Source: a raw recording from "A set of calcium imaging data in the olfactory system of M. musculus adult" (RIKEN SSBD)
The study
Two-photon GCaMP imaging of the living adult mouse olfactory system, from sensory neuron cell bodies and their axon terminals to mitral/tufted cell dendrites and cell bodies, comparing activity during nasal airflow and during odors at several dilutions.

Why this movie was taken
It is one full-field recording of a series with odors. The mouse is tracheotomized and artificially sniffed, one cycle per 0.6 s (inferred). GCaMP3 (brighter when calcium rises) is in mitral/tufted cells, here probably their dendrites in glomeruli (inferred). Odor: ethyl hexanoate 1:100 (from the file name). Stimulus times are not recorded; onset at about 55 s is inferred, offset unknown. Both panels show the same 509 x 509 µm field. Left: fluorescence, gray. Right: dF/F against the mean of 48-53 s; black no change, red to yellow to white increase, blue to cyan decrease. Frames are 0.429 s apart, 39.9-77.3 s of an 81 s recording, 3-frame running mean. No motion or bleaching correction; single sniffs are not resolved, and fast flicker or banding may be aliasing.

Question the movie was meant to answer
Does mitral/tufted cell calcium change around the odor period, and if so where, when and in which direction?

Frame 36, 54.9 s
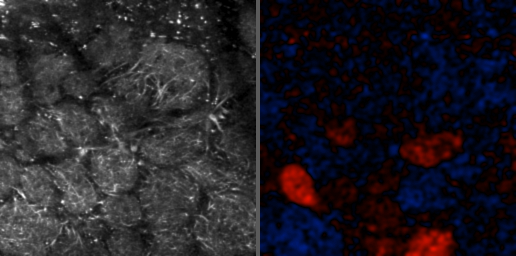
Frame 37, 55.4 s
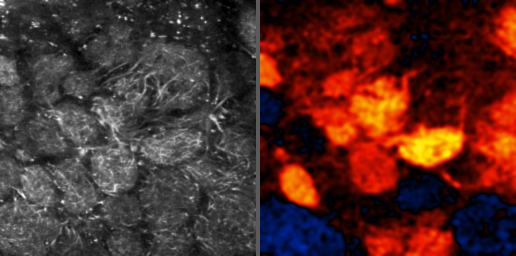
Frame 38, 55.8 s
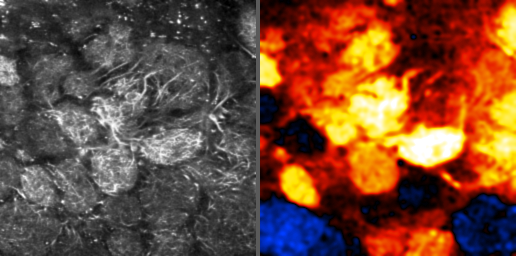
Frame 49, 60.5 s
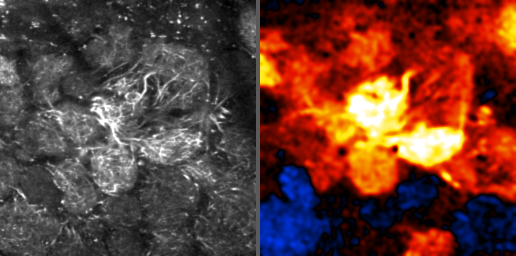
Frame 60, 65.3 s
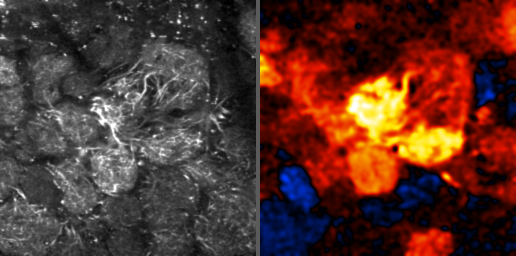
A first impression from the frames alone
One glomerulus goes on, off, then on again during a single odor recording. Frames: the oval tuft is among the first to rise (54.9 s), peaks by about 55.8 s, is below baseline from 57.5 s to about 71 s, then is strongly active from 73.0 s and still raised at 77.3 s. The notes report the same sequence in two further trials. Known: GCaMP3 decay cannot take a signal below baseline, and strong odor can push sensitive sensory neurons into depolarization block. Inference: a very sensitive input is blocked at 1:100 and returns as odor thins, or strong inhibition silences the tuft and later lifts. Either way, this glomerulus would report presence of odor and its clearing with the same sign, with silence between.

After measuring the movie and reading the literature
Smell-map unit fires, falls silent, fires again
In three of three repeats of the same strong odor, one small unit of a mouse's olfactory bulb switched on for about two seconds, sat below its resting level for about thirteen seconds, and switched on strongly again about four seconds after the odor appears to have ended; why is untested.

What is not known comes first. No valve trace, dilution series, solvent trial, sensory-terminal movie or drug condition was available, so no cause has been tested. All data are three trials of one odor in one field.

Mitral and tufted cells are the bulb's output; their tufts fill glomeruli, each fed by one type of sensory neuron. During ethyl hexanoate 1:100, one oval glomerulus goes on, off and on again in 3 of 3 trials. It rises at 54.95 s, peaks at +105 to +128%, then from 59 to 70 s averages 17-21% below rest. Its highest value in that period is lower than its lowest value before odor. It starts to rise again near 71 s and reaches about +90%. Movement, neuropil spill, baseline choice, offset and the 3-frame running mean do not explain this.

How general is it? Of 18 regions excited in all trials, 2 show the full sequence: the oval and one cut by the edge. Six show a late second rise. The claim is therefore about one complete glomerulus.

Timing is the useful addition. Five of 23 regions step at 66.3-67.8 s in all trials, which I infer is odor offset; the oval steps in none. It returns about four seconds later. Suppressed lower-left tissue relaxes during odor and recovers by about 67.5 s, so shared lateral inhibition alone fits poorly. That comparison rests on one region, and its single-frame jump fails my noise criterion.

Several results go against the attractive story that sensitive inputs block. Of three regions that respond first in all trials, only the oval falls silent and returns, and the edge region is not early. Another glomerulus shuts off and never returns. Sniff-locked signal was too small to test loss of input. I therefore give sensory block or adaptation about 35%, local inhibition 30%, and a slow network OFF response 22%. A second delivery is unlikely, given staggered rises and prompt responders that stay quiet, but it cannot be eliminated.

The nearest opened paper is PMC13066794, where mouse glomeruli show OFF excitation but ON and OFF groups hardly overlap. PMC8059884 shows biphasic input and stronger adaptation at high dose. What remains new is the three-phase sequence in one output glomerulus with a delayed return. The source paper and its Figure S4 could not be read. This is a solid observation and a new case of a known kind, with an open mechanism.

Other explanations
1. Inhibition of this glomerulus that later lifts (about 30%). For: models predict high-affinity glomeruli become non-monotonic through feed-forward inhibition (PMC11908152). Against shared lateral inhibition only: suppressed lower-left relaxes at +1.2 to +1.6 %/s and crosses its half-rise at 67.4-67.8 s, while the oval is flat until about 71 s. That contrast rests on one clearly suppressed region whose single-frame jump (11-16 points) does not pass my noise criterion (0 of 3 trials). Intraglomerular or presynaptic inhibition is not excluded.
2. Slow network OFF response or rebound (about 22%). For: OFF excitation and rebound after suppression occur in mouse M/T glomeruli (PMC13066794). Against: return is delayed about 4 s, and the oval was ON first.
3. Second valve event, re-exposure, delivery change, or odor metabolite/impurity (about 10%). Against: late rises are staggered (TR half 70.4, oval 72, top 73 s); (103,170) and (172,242) have no second response in 3/3 trials. No stimulus trace exists, so not eliminated.
4. Artefact (under 3%): motion, bleaching, baseline choice, spill, smoothing; see controls.

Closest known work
NEAREST: PMC13066794 (opened, passages), mouse M/T dendrite glomeruli. Same: OFF excitation, rebound after suppression. Differs: ON and OFF ensembles nearly mutually exclusive; here the same glomerulus is strongly ON, silent, then strongly active late.
PMC8059884 (opened, passages): biphasic glutamate responses in 3.5% of pairs; stronger adaptation at high dose. Differs: 2-4 s odors; no return after offset in passages read.
PMC11908152 (opened, passages): increasing-decreasing responses linked to sensitivity. Differs: across dose, not time; authors say not rapid adaptation.
PMC9925048 (opened, passages): locust sensory neurons; excitatory and offset are separate motifs.
PMC3578271 (opened, passages): mouse juxtaglomerular OFF cells.
PMC5890244, PMC6175855, PMC3610170, PMC9352350 (opened, passages): no such sequence in passages read.
LEFT AS NEW: the full three-phase sequence in one mammalian output glomerulus, with a return about 4 s after the inferred offset. Depolarization block in fly sensory neurons and a mouse odor-afterimage paper are memory leads only; searches did not return them.

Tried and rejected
Uniqueness of the late rise: rejected, 6 of 18 excited ROIs have it. 
'Earliest responders are the ones that block': not supported, 1 of 3. 
Lower-left single-frame jump as proof of offset: 0 of 3 under the noise criterion; its slower rise is clear in traces only. 
Sniff-locked aliasing as a test of lost input: oval already near noise at baseline (0.6-1.8% vs 0.6-0.8% silent), though the measure finds about 5-6% in the active neighbour; undecided. 
Texture match between first and late brightening (r 0.64-0.75): weak, since bright pixels change most. 
Dark background ROI follows the general signal at +40 to +75% at onset, so spill or scatter exists; it has the wrong sign for the dip. 
Processing: a 3-frame running mean blurs times by about 0.43 s and could not create a 13 s floor; single-plane data, no projection or trial averaging. The excerpt starts at 39.9 s and ends at 77.3 s, so an earlier stimulus and the end of the late phase are unseen.

